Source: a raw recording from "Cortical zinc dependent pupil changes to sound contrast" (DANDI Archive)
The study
Awake head-fixed mice heard random-chord background sounds of equal mean level but low or high contrast (narrow or wide spread of sound levels) while auditory cortex was imaged and the pupil filmed. The authors ask whether contrast affects pupil diameter and whether synaptic zinc matters, using the zinc chelator ZX1, ACSF vehicle and ZnT3 knockout mice.

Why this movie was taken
It is one trial of many, not chosen for its content and possibly uneventful; a vehicle control. Wild-type C57BL/6J male AA0353, 47 days old, after cortical ACSF infusion. Right auditory cortex; viral GCaMP6f (CaMKII promoter, mainly excitatory neurons) brightens as calcium rises with firing. Left: fluorescence. Right: dF/F against each pixel's 25th percentile in the clip, black -5.1%, white +106.1%; field-wide mottling can be depth shift, not firing. 5 frames/s, 170 frames, 0-33.8 s. Silence 0-4 s; high contrast (40-70 dB) 4-14 s; low contrast (50-60 dB) 14-24 s; then silence. Motion-corrected by the authors; three-frame smoothing blurs timing; no bleaching correction. Eye not shown; scale not recorded; view may be rotated or mirrored.

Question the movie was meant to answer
Does activity in this field change with sound onset, contrast switch or sound end, and in which cells, if any?

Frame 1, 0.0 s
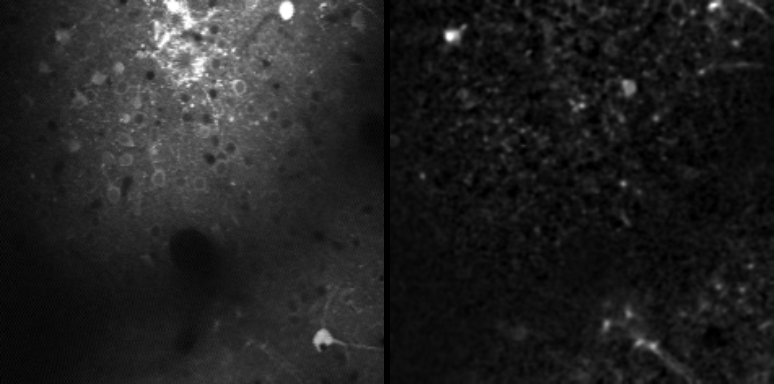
The tissue is auditory cortex in an awake mouse, where excitatory neurons receive thalamic and local cortical input and inhibitory neurons and neuromodulators set their gain. Spikes open voltage-gated calcium channels, and GCaMP6f reports the calcium that enters, rising quickly and decaying over hundreds of milliseconds. In other work, auditory cortical neurons adjust their gain to sound contrast, and synaptic zinc released with glutamate influences that gain. This vehicle trial asks whether these cells respond to sound onset, the contrast switch or sound end.

Many somata appear as rings because the indicator stays largely out of the nucleus. Small dark discs are probably unlabelled cells or cross-cut capillaries, and the large dark oval is probably a vessel or its shadow. Two very bright, filled somata, one with a long process, probably express heavily; their lack of strong dF/F means brightness alone does not mean firing.

In the silence before sound, activity is sparse and spontaneous. One soma at the upper edge of the labelled population and a ring-shaped cell beside the bright neuropil stand above their own baselines, as do scattered puncta and a thin process near the lower filled cell, probably a dendrite or axon. Most of the other somata are near baseline.

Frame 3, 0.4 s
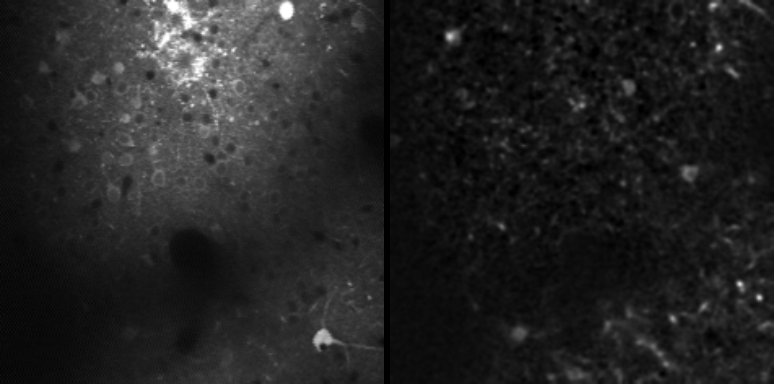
Still in silence, the cortex keeps up its sparse, unsynchronised activity, with a few excitatory cells active at different times. A soma on the sparsely labelled side of the population, barely above baseline at first, rises over both intervals, and a second soma in the dim tissue below the large vessel also strengthens. Probably each fired one or a few spikes, since calcium entry is fast, although smoothing stretches the apparent rise. Meanwhile the two somata active at the start fade, as expected when calcium is cleared and GCaMP6f releases it.

Around the lower filled cell, the previously bright process dims while new puncta and short fibre segments appear. These could be active boutons or dendrites. However, fine structures also appear and vanish elsewhere near the field's edge, so a small depth shift bringing different processes into focus is at least as likely. It could also contribute to the somatic changes. None of this is sound-evoked.

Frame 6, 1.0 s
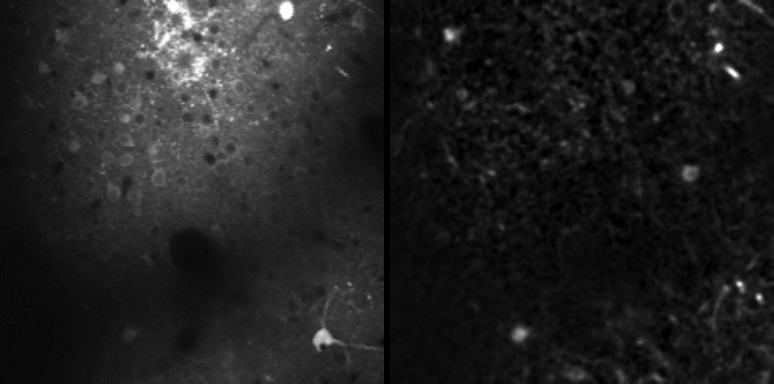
The cortex remains in silence with sparse activity, and individual excitatory cells still follow separate time courses. The soma below the large vessel keeps strengthening, most clearly in the last two frames, while the soma on the sparsely labelled side holds its level and the ring-shaped cell beside the bright neuropil fades further. A held signal probably means repeated spikes, since GCaMP6f would otherwise decay over this time. The upper-edge soma also stays raised instead of continuing to fade.

Near the lower filled neuron, the beaded process seen at the start breaks up and is nearly gone, while a different structure, the neuron's own ascending dendrite, brightens along one edge. Its soma rim rises only slightly. One process replacing another fits a depth shift better than a dendritic calcium event, though a small one isn't excluded. The same shift probably brightens a short fibre segment and punctum near the upper filled cell, and may contribute to the somatic changes too. Sound has not begun.

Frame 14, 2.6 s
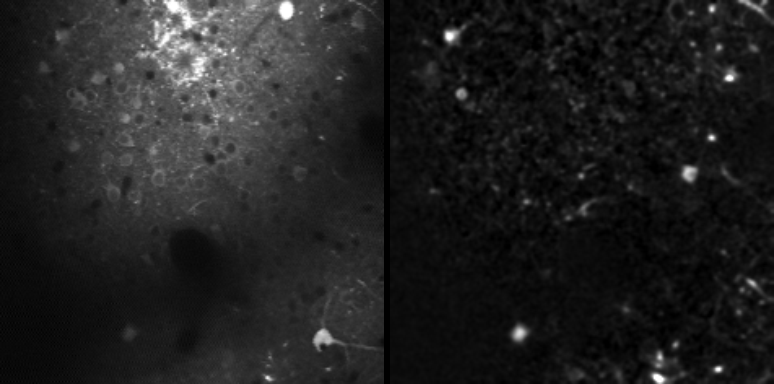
The cortex is still in silence, and the drifting imaging plane now explains more of the change than new firing does. Fine processes replace one another. The lower filled neuron's ascending dendrite peaks just after 1.0 s and then fades, while a curved fibre above the large vessel, another near the soma on the sparsely labelled side and bright puncta at the lower edge appear by 2.4-2.6 s. The same new structures are visible in raw fluorescence, and one ring-shaped soma outline surfaces briefly around 2.0 s, as expected if different depths pass through focus, perhaps because the animal moved.

The soma on the sparsely labelled side climbs gradually from about 1.8 s, the soma below the vessel brightens early and then holds, and the upper-edge soma dips and recovers. A small soma in the labelled population also strengthens as its outline sharpens. Their separate time courses allow for independent spontaneous spiking, but the drift makes my earlier inference of repeated spikes from a held signal less secure.

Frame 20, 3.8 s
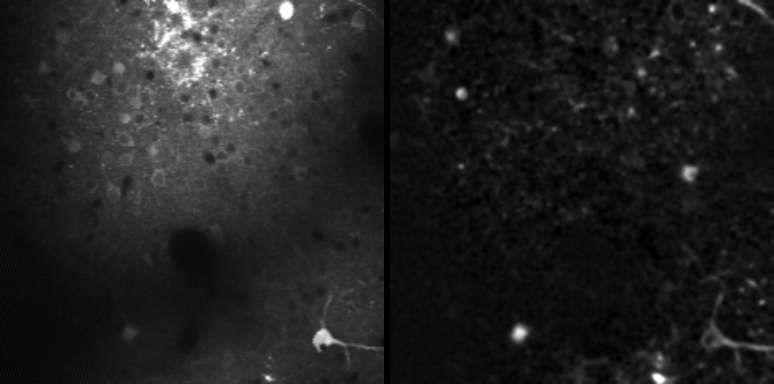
In the last moments of silence, the lower filled neuron changes abruptly. At 3.8 s its soma rim, ascending dendrite, lateral process and a side branch rise together, after staying near baseline, and the beginning of a burst, with spikes admitting calcium through soma and dendrites, explains this best. The dark cell bodies around the neuron keep their place and contrast, which argues against a sudden change of depth, although a few fibres and neuropil puncta brighten in the same frame. The dark soma centre is uninformative, since so bright a cell may be saturated there. Frame smoothing mixes in the frame at sound onset, so much of what shows at 3.8 s may belong to 4.0 s, and this isn't clearly a pre-sound event.

Before that, the curved fibre above the vessel and several puncta fade by about 3.2 s, probably leaving focus. The upper-edge soma declines over about a second, through falling calcium, drift or both. The soma below the vessel, the one on the sparsely labelled side and the small soma in the labelled population are still raised, but each has turned or is turning downward between about 3.4 and 3.8 s, before the sound.

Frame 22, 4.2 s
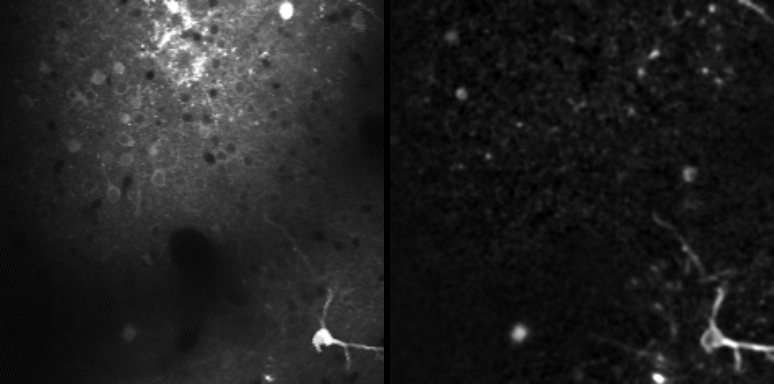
As the sound begins, one neuron gives the strongest candidate for an onset response, while the other excitatory cells share none. The lower filled neuron's soma rim, ascending dendrite, lateral process and side branch brighten together and peak at 4.0-4.2 s, as expected when a burst floods soma and dendrites with calcium. About nine tenths of the tissue that brightens strongly belongs to this cell, and dark neighbouring cell bodies keep their contrast, so firing fits better than a depth shift. A long oblique fibre appears at the same moment, pointing toward the tip of the dendrite. It could be a distal branch of the same cell or a separate active process.

Allowing for smoothing, the rise starts at about 3.9-4.0 s. That is within a frame of sound onset, but too close to say which came first, and one event in one trial could be spontaneous. No ring-shaped soma in the labelled population clearly rises. The soma on the sparsely labelled side, the one below the vessel and the small soma in the labelled population keep dimming, a decline that began just before the sound, so sound needn't have caused it.

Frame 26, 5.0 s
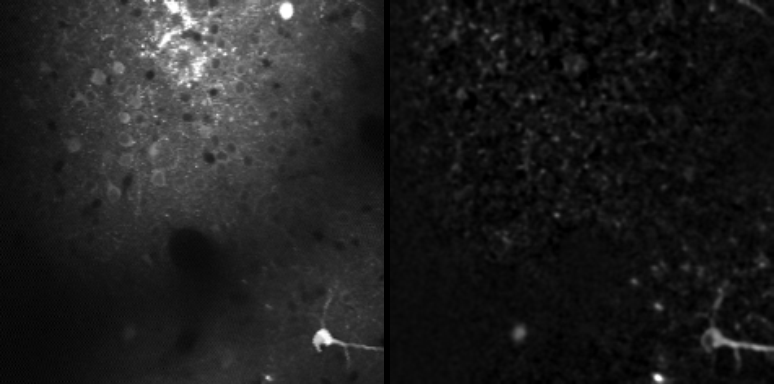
One second into the high-contrast sound, the lower filled neuron is clearing its calcium in the order expected after a burst. Its ascending dendrite and the oblique fibre keep only about a third of their peak rise at 5.0 s, while its thicker lateral process keeps more than half and the soma rim also fades slowly. Thin processes have more membrane for their volume, so they clear calcium faster; the lack of matching change in nearby dark cell bodies again favours firing over defocus.

The other excitatory somata still show no shared response. The soma on the sparsely labelled side and the small soma in the labelled population fall toward baseline, while the soma below the vessel dims but stays raised.

One punctum among the labelled somata starts to climb from about 4.4 s, soon after sound onset. It could be an active bouton or a dendritic segment. Meanwhile fine mottling grows through the labelled neuropil, and a faint soma outline surfaces beside its brightest part by 5.0 s. Sound-driven axons and dendrites could contribute, but neighbouring speckles brighten and darken together, so shifting depth probably explains most of it.

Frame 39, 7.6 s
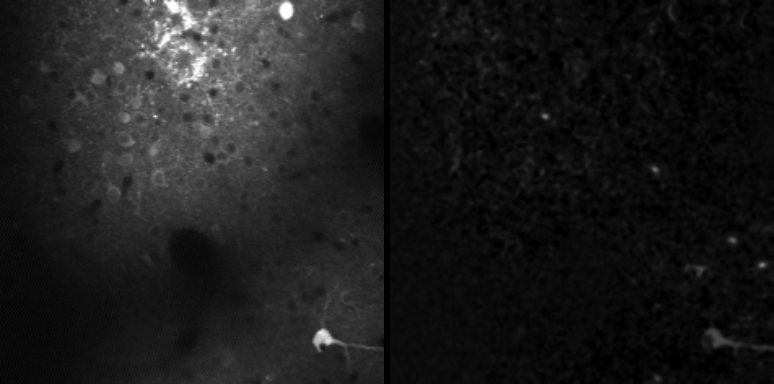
Well into the high-contrast sound, the cortex becomes quieter in dF/F, with no sustained response shared across the excitatory somata. The soma below the vessel fades gradually until it is barely detectable by about 7 s. The lower filled neuron's ascending dendrite is lost before its soma and lateral process, which dim but stay above baseline. That order fits calcium clearance after the burst near 4.0 s, but the tail lasts over three seconds, so tapering firing, slow clearance in a heavily labelled cell or some drift must prolong it. Drift is possible because the lower-edge punctum and the neuropil mottling weaken over the same period. The mottling's loss while sound continues also argues against a lasting, widespread sound-driven rise.

A few fine structures run against this trend. The punctum among the labelled somata reaches a plateau by about 5.8 s and holds it to 7.6 s; it began climbing within half a second of sound onset, so sustained sound-driven activity in one bouton or dendritic segment is possible, as is a process drifting into focus. The branched structure and two puncta above the filled neuron persist too, while another punctum appears only at 7.6 s.

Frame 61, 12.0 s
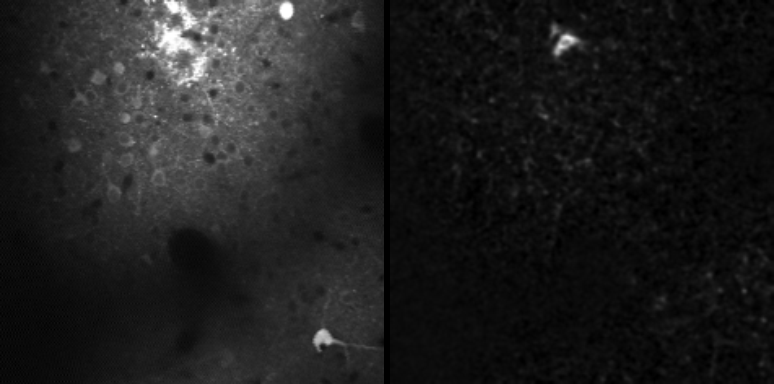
Two separate parts of the brightest labelled neuropil now light up in turn, further good candidates for real calcium events. A ring around a dim core starts on one side at 7.8 s, peaks there at 8.2 s, about double its baseline, and spreads more weakly to the far side by 8.4 s. It loses about half its rise in half a second and lingers faintly until about 10.6 s, as expected for calcium entry followed by clearance. The ring was already visible in raw fluorescence and stays in place, while its neighbours barely change, so local calcium fits better than drift. A compact patch next to it then rises from 11.4 s and peaks at 11.8-12.0 s, with the ring quiet.

The ring is much wider than nearby somata, so it is probably clustered dendrites or the branches of one cell. If glia express the indicator, a glial calcium event is possible, and the spread around the ring doesn't separate the two.

Neither event marks a sound transition, and the somata stay near baseline. The lower filled neuron fades to baseline, while diffuse mottling returns from 11.2 s, probably through renewed drift.

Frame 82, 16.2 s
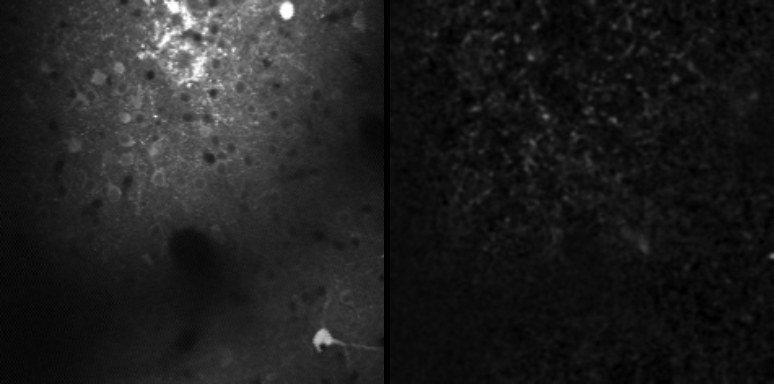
The cortex passes from high to low contrast at 14.0 s without a shared response, but one small body beside the large vessel flashes just then. It is at baseline until 13.8 s, rises from about 14.0 s, peaks about 40% above baseline at 14.4 s and is nearly gone by 15.0 s. It is the only structure in the field to brighten strongly at the switch. The fast rise and fall, with little change in the tissue around it, suit a calcium event in a small soma or dendrite, possibly triggered by the switch but equally possibly spontaneous.

Before the switch, the compact patch beside the ring drops sharply by 12.8 s and is nearly gone by 14.0 s, as calcium is cleared. A small, elongated body on the opposite side of the vessel is faint at 13.4 s, peaks at 14.0 s and then fades, so its rise precedes the switch. The punctum among the labelled somata, raised since soon after sound onset, persists across both contrasts.

By 14.8 s fine mottling and fibre segments spread through the labelled neuropil and remain to 16.2 s, while tissue around the lower filled neuron quietens. Changed axonal or dendritic activity is possible, but newly resolved fibres and soma outlines near the vessel favour a depth shift.

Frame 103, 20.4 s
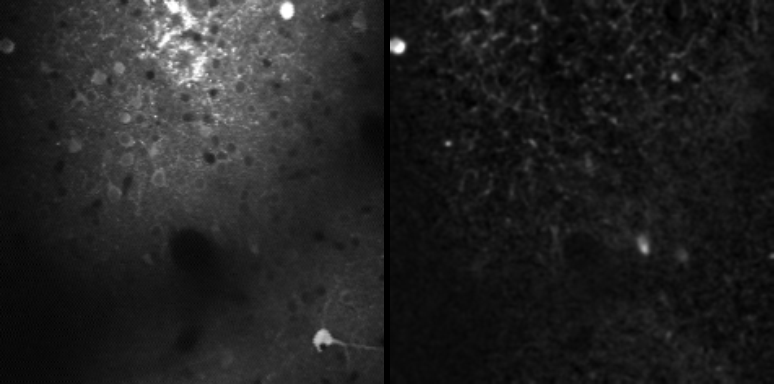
One excitatory neuron at the edge of the imaged field, beyond the main labelled population, now gives the strongest somatic signal so far. Its soma is barely above baseline at 16.2 s, forms a faint ring at 16.8 s, strengthens by 17.6 s and climbs steeply by 18.4 s, then stays high through 20.4 s. The ring's dim centre fits a nucleus that excludes GCaMP6f. Repeated firing could sustain this plateau, because calcium from a single burst would largely clear within two seconds. The cell also emerges in raw fluorescence, so movement into focus remains possible, but nearby tissue changes far less. Its rise begins a little over two seconds after the contrast switch, so it isn't a prompt response, and one cell in one trial can't show a low-contrast effect.

The small body beside the vessel that flashed at the switch brightens again, more weakly, at about 16.8-17.0 s with no sound transition, so its earlier flash was probably spontaneous. The elongated body across the vessel brightens again, slowly, with a fainter neighbour. Fine fibres and several faint soma outlines also surface, favouring continued depth drift. The other somata show no comparable rise.

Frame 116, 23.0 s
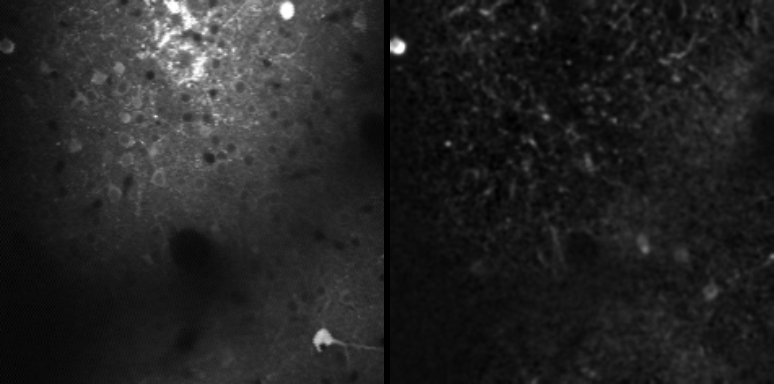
The edge neuron keeps its calcium high throughout the low-contrast sound so far, its soma still near the top of the dF/F scale at 23.0 s. A plateau of more than four seconds far outlasts GCaMP6f decay, so the cell is either firing repeatedly or staying in focus after moving in. Values above the display limit could hide smaller calcium changes.

Near the large vessel, two bodies trade places. The elongated one is bright until 21.2 s, dims by 21.6 s and is weak at 22.2 s, just as its fainter neighbour peaks; by 23.0 s the neighbour has faded and the first partly recovers. Successive spiking in two cells could produce this, but so could shifting depth. Drift is more likely, because a curved fibre persists from about 22 s, diffuse signal spreads beside the labelled population, and a new soma and an oblique fibre emerge near the field's edge by 23.0 s.

No sound transition occurs here, and the other labelled somata show no shared rise.

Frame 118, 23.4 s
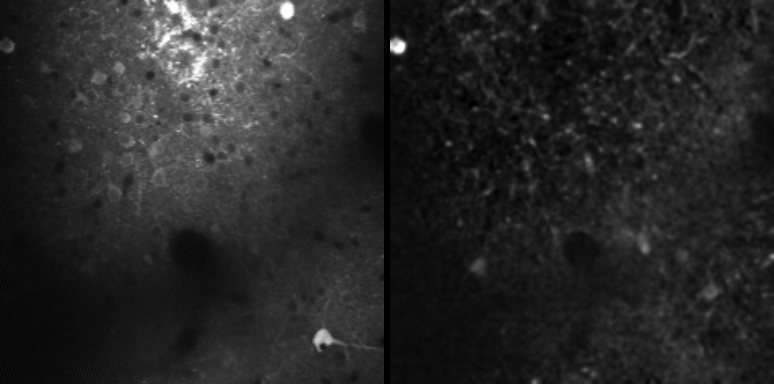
One excitatory neuron in the dim tissue beside the large vessel starts a possible calcium event late in the low-contrast sound. Its soma is barely above baseline at 23.0 s, then brightens in both following frames. Spikes could raise GCaMP6f fluorescence this quickly, although smoothing blurs the onset. The rise comes before the sound ends at 24.0 s, so it isn't an offset response.

The labelled tissue brightens broadly at the same time, by a few percent within about half a second, in the population, beside it and near the lower filled neuron. Shared neuropil activity could do this, but the tissue is probably also moving through the focal plane, which makes firing in the single soma less certain. The soma that emerged near the field's edge loses its clear ring and looks more filled, as expected if the optical section leaves its nucleus. The curved fibre by the vessel fades as diffuse signal grows on the vessel's other side.

The edge neuron stays near the top of the dF/F scale, and the elongated body remains raised as its neighbour dims slightly. The labelled population still shows no shared somatic rise.

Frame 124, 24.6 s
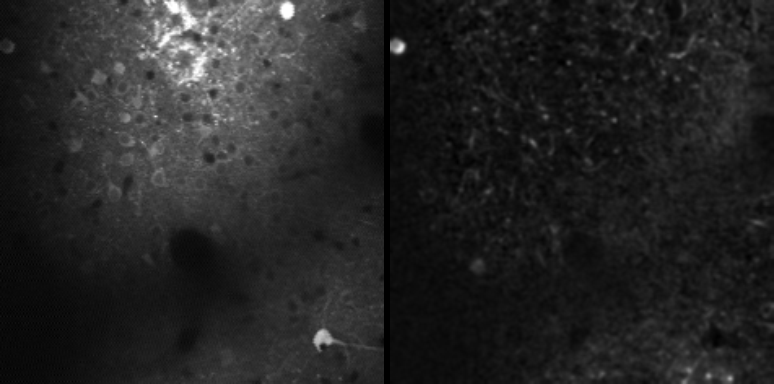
The edge neuron starts to lose its long plateau as the sound stops at 24.0 s. Its fluorescence turns down at about 23.8-24.0 s and drops from nearly 200% above baseline at 23.4 s to about 115% by 24.6 s; it still looks fully bright in dF/F only because both values exceed the display limit. Tissue around it stays almost constant, so reduced firing fits better than defocus. The coincidence suggests that sound helped sustain its firing, but the cell began firing mid-sound, so chance remains possible.

The excitatory neurons show no shared offset rise. Offset-responsive neurons are known in auditory cortex (PMC8673837), but here most raised signals fall. The broad brightening of the labelled tissue peaks at about 23.8-24.0 s and reverses over the next second. The elongated body dims from 23.8 s and is lost by about 24.4 s; the soma near the field's edge disappears by 24.2 s, and the soma in dim tissue beside the vessel weakens after 24.2 s. Less activity could contribute, but so could a depth shift: puncta below the lower filled neuron rise gradually from before sound end as that neuron darkens, and different fibres appear. Movement at sound end can't be tested without the animal's behaviour.

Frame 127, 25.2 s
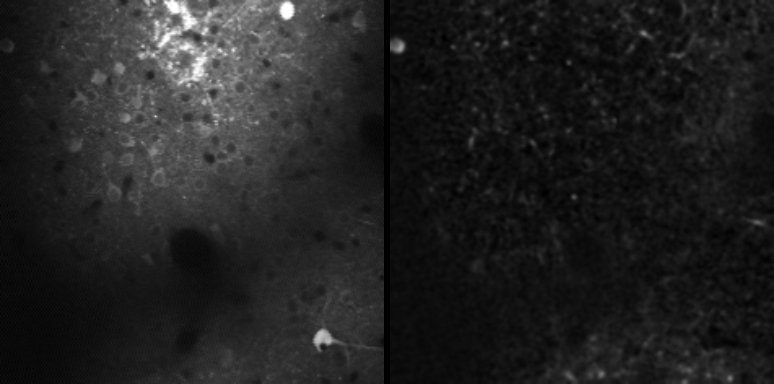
The edge neuron keeps losing its calcium after the sound, from about 115% above baseline at 24.6 s to 80% at 25.2 s, so it now drops below the dF/F display limit. The fall, under way since about the moment of sound end, is smooth, with a time constant near 1.5 s. That is slow for GCaMP6f after a few spikes, so firing probably tapers off, or a large calcium load takes time to clear. Surrounding tissue changes much less, which makes defocus unlikely. One cell that began rising mid-sound still can't establish that the sound drove it.

The rest of the cortex also quietens, with no delayed offset response in the labelled somata. The soma beside the vessel fades almost to background, as calcium clearance would allow. The punctum among the labelled somata, raised throughout the sound, is also fading, though its decline began before sound end. Puncta below the lower filled neuron, the diffuse glow beside the labelled population and much of the mottling weaken together, while the darkened filled neuron moves back toward baseline. That joint reversal suggests the tissue is partly returning from a depth shift. A short fibre at the field's edge persists, and another fibre and a punctum appear, probably coming into focus.

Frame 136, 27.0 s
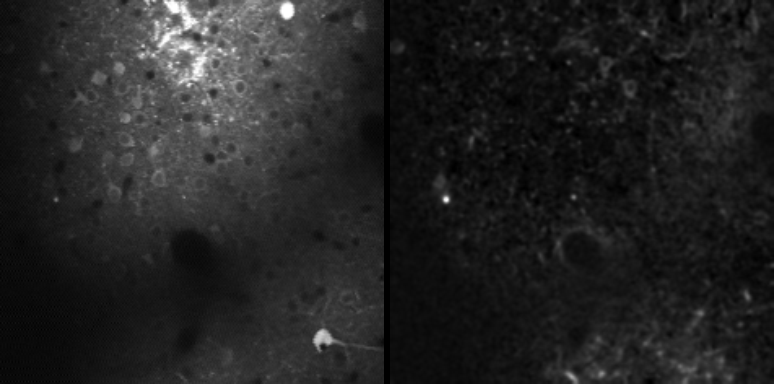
A thin neuronal process on the sparsely labelled side now gives one of the clearest candidate calcium events. Nearly two seconds after sound end, the process and its puncta brighten together, from almost nothing at 25.6 s to strong signal by 25.8-26.0 s, then fade by 26.4 s and are nearly lost by 26.8 s. Spikes invading an axon or dendrite could produce this near-synchronous rise and fast decay. A nearby soma follows about one frame later, peaks around 26.0-26.4 s and fades more slowly, while the bright punctum touching it stays high to 27.0 s. They may belong to one cell, but no continuous connection is visible. Brief movement remains possible, because other short segments appear and fade alongside.

The edge neuron continues down almost to baseline. At 27.0 s two ring-shaped somata beside the bright neuropil begin to brighten in place, probably the start of new firing. Lower-edge fibres and the vessel rim also emerge. The vessel's dark outline is now about 6% narrower than for most of the sound, so constriction could expose the tissue at its rim, though a depth shift could too. Too few cells change, too late, to indicate a shared offset response.

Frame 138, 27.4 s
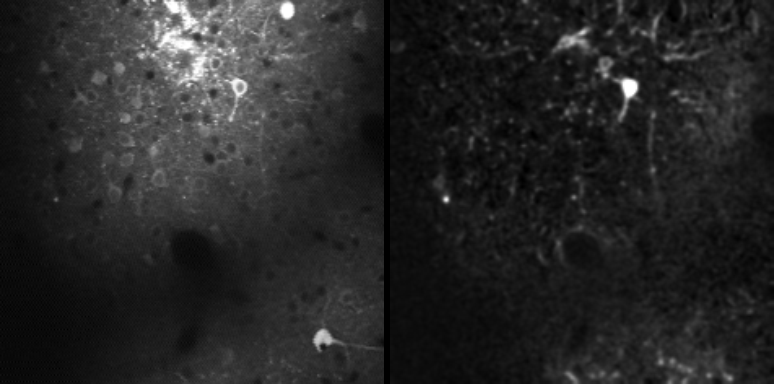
An excitatory neuron beside the brightest neuropil now gives the strongest firing-like event seen so far in this trial's silence. Its soma is a faint ring at 27.0 s, brightens with its descending dendrite at 27.2 s and exceeds the dF/F display limit by 27.4 s. In raw fluorescence it was already a resolved ring and brightens in place, so a burst of spikes admitting calcium through soma and dendrite fits better than defocus. The neighbouring ring-shaped soma rises at the same time but is already dimming at 27.4 s, as a shorter burst would allow.

This is a shared event: about twenty separate structures around the two somata brighten within the same two frames, including a long, beaded fibre, several horizontal processes and a branched structure that largely overlaps the compact patch active at 12.0 s. That patch can therefore be recruited alone or together with its neighbours. Most labelled somata stay near baseline. Brief, spontaneous co-activation of a small local group, with its dendrites and axons, explains this best, perhaps with movement adding to the fibres. At more than three seconds after sound end, it isn't a prompt offset response.

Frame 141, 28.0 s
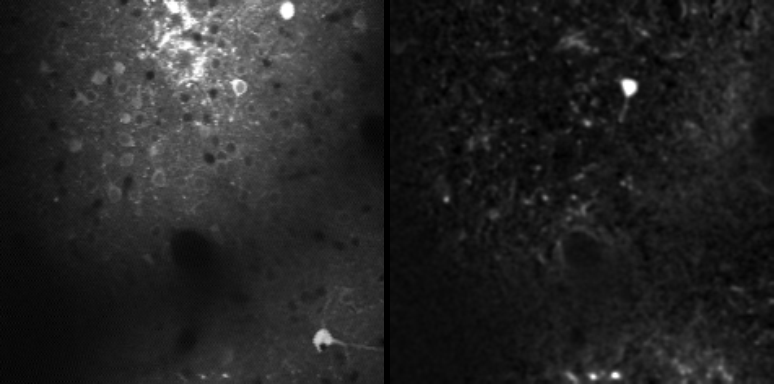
The excitatory neuron beside the bright neuropil is now clearing the calcium from its burst. Its soma stays above the dF/F display limit to 28.0 s, but its raw ring dims from 27.6 s, so the recovery has begun. Its descending dendrite fades sooner and further, as expected for a thin process with more membrane per volume to pump calcium out. The ring stays resolved and in place, which strengthens the case for firing over defocus.

The neighbouring soma is nearly back to baseline by 27.8 s, fitting a smaller burst. The beaded fibre is almost lost by 27.6 s, while the horizontal processes and branched structure fade more slowly. Their joint decline fits a brief co-activation, though the fibre's abrupt loss also suits a movement ending.

Puncta at the lower edge brighten by 27.8-28.0 s as others there weaken, and fine processes emerge above the large vessel at 28.0 s. They could be active axons or dendrites, but renewed depth shift is at least as likely. The other labelled somata stay quiet.

